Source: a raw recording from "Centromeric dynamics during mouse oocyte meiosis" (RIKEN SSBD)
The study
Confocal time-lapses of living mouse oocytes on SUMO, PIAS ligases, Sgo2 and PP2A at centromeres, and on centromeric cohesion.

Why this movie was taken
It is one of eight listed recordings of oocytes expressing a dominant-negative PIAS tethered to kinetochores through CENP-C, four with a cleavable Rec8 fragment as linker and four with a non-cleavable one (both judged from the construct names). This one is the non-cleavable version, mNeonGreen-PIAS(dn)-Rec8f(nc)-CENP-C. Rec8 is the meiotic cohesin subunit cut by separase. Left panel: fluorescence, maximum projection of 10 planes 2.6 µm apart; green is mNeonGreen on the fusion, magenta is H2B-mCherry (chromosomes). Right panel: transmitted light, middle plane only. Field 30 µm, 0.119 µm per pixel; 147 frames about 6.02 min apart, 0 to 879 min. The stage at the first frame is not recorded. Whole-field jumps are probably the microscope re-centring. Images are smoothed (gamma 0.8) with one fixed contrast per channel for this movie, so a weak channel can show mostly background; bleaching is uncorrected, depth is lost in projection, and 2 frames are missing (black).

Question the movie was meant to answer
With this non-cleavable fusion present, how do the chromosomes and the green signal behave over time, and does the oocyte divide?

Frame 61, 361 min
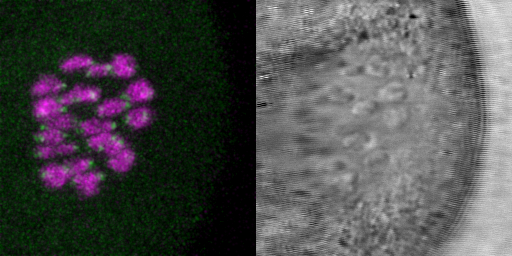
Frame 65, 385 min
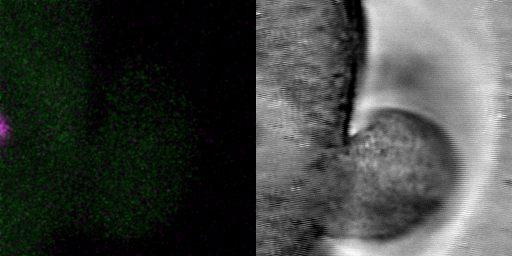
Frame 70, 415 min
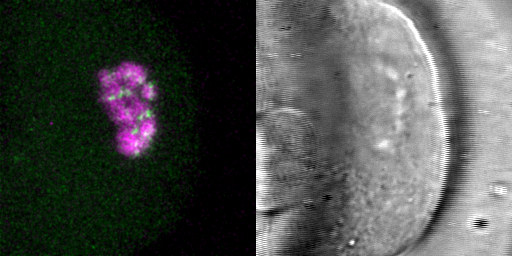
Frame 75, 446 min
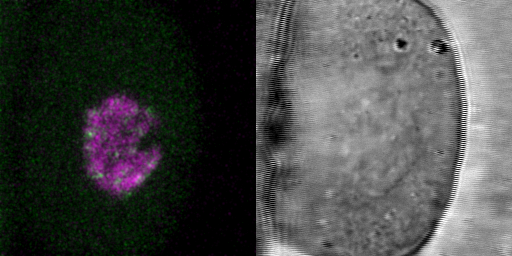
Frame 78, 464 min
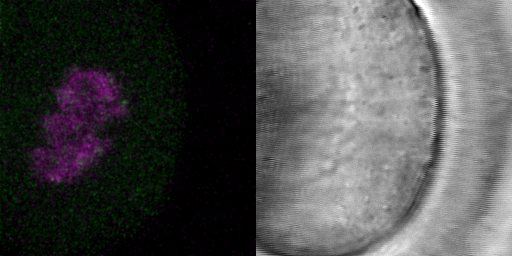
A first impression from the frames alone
Anaphase I begins with the chromosomes still about 13-16 µm from the cortex in this plane, and the set followed afterwards lies in a very large rounded compartment. Seen: from 319 to 373 min the array centre stays about 13-16 µm from the visible cortex. About 30 bodies appear at 379 min, and by 409-421 min one compact set lies in a protruded lobe, later a rounded compartment about 32-36 µm across. Known: late spindle migration or poor asymmetry can yield oversized polar bodies (PMC6168559). Inference: cytokinesis was unusually symmetric, with anaphase not delayed until the spindle reached the cortex. A cleavable-linker oocyte in this series also made a very large polar body, so the shared PIAS(dn)-CENP-C part, mRNA injection or imaging stress are candidates, and the non-cleavable Rec8 linker is not singled out.

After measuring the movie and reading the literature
Oversized first polar body in one mouse egg
One immature mouse egg divided so that about half its chromosomes ended up in what is probably an unusually large polar body, but the gap measured to the nearest edge does not show that the division apparatus was too far in, because that apparatus pointed up or down through the image.

The first meiotic division of a mouse oocyte is normally very unequal: the spindle moves to the cortex and half of the chromosomes leave in a small polar body. Spindle position in depth, whole-cell volume and cause could not be tested here; there is no stack, spindle marker or control.

What is seen, in one oocyte: before anaphase the chromosomes' centre lay 14.3-16.9 µm from the visible edge and the nearest chromosome 5.5-8.9 µm. At 379 min the chromosome peaks rose from 20-22 to 28, consistent with anaphase I. The field lost the chromosomes for about four frames and recovered one compact set in a lobe beside a larger body. That lobe rounded up to 34-38 µm by arc fits or 27-35 µm by whole-outline fits.

I infer, at about 80%, that this is an enlarged polar body. The late chromosomes formed one compact array in only 5 of 50 frames, against 38 of 50 to 57 of 57 in four other movies, and their H2B sum stayed low, 439 against 780-883. Two measurements weaken this. L7, followed as a retained set, scatters almost as much, and the half share of H2B occurs in all six movies, so neither identifies a polar body alone.

The distance argument fails. The metaphase plate is face-on, ratio 1.05, against about 1.95 in side-on plates measured the same way. The spindle therefore pointed near the optical axis, the two anaphase sets overlapped in projection, and the lobe appeared partly as an out-of-focus shadow. The distance runs sideways from the spindle and says little about whether a pole had reached the cortex. The projection and single transmitted plane thus produce the apparent gap, though not the large lobe; re-centring hid the furrow. Nor is the value abnormal: published midzone-to-cortex means are 7.1 µm for non-perpendicular and 23.8 µm for perpendicular spindles (PMC6168559). 'Unusually symmetric' is too strong as well: 27-38 µm would be about 5-15% of an assumed 72 µm oocyte.

PMC6168559 found enlarged polar bodies in 9 of 64 mock-depleted oocytes and showed that cortical spindles lying at an angle can divide near-symmetrically without protrusion. That is the likeliest mechanism here, untested. One of five other movies has a measured large polar body and carries the cleavable linker, so the non-cleavable fragment is not implicated; three others cannot be judged. The record is silent and the paper was not found. The finding is probably real but ordinary.

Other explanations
Geometry, alternatives to the 45% mechanism: (1) spindle pole already at the cortex above or below this plane, with a larger than usual lobe, about 35%. For: face-on plate, out-of-focus lobe in frames 65-68. Against: the green projected edge rises within about 2 µm of the transmitted edge, giving no sign of a strongly oblique cap, though transmitted light is not sectioned. (2) Anaphase of an unmigrated or half-migrated spindle, the first reader's reading, about 20%. Against: nearest chromosomes 5.5-8.9 µm from the edge, so the plate is already off-centre. Identity: (3) the compartment is the oocyte cut near its surface, or a section of the oocyte, about 12%. For: scatter also seen in L7. Against: larger body in the same frames; outline curving in at top and bottom in frames 96-147. (4) An ordinary polar body whose size is overstated by swelling or by the section, about 8%; at frame 69 it was already about 30 µm long, so swelling alone is unlikely. Cause: (5) the shared PIAS(dn)-CENP-C fusion, about 10%, with no control to test it.

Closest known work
Nearest: PMC6168559 (opened, passages), mouse oocytes, anaphase I. Enlarged polar bodies in 14% (9/64) of mock-depleted and 49% (53/108) of Mos-depleted oocytes. Large polar bodies also arose with the spindle next to the cortex. Non-perpendicular cortical spindles that do not migrate or protrude give near-symmetrical cleavage in untreated oocytes. Mean midzone-to-cortex distance at anaphase onset 7.1 µm (non-perpendicular) and 23.8 µm (perpendicular), so 14-17 µm is not by itself abnormal. Maximal protrusion height about 18 µm. Same: enlarged polar body, spindle geometry as cause. Different: spindle, actin and membrane were imaged there; no PIAS or CENP-C fusion. Left as new: only that it was seen in one oocyte with this fusion. PMC4074394 (opened, passages): DMSO gives large polar bodies (e.g. 2-fold normal size) without spindle migration or actin cap. PMC8962687, PMC11095938 (abstracts only): large polar bodies after LRRK2 or FMNL2 loss. PMC3256179 (abstract only): cAMP elevation gives daughters of similar size.

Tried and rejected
Half of the H2B as evidence for a polar body: rejected, since it is 0.47-0.57 in every other movie. Scatter as a polar-body signature: weakened, since L7 scatters as much. Inferring 3D cortex distance from the fitted edge radius (mostly 26-33 µm) and an assumed oocyte radius of about 36 µm: rejected, because fits from a 30 µm chord vary by several µm and transmitted light is not sectioned. Green projected edge profile as a test of an equatorial plane: sharp 2 µm rise, then a slow rise over about 15 µm, not decisive. Volume ratio: not measurable; with an assumed 72 µm oocyte, 27-38 µm spheres are roughly 5-15%. Growth of the protrusion in frames 65-68: rejected, stage and focus shifted. Edge fits before frame 50 failed because the edge was mostly out of view.

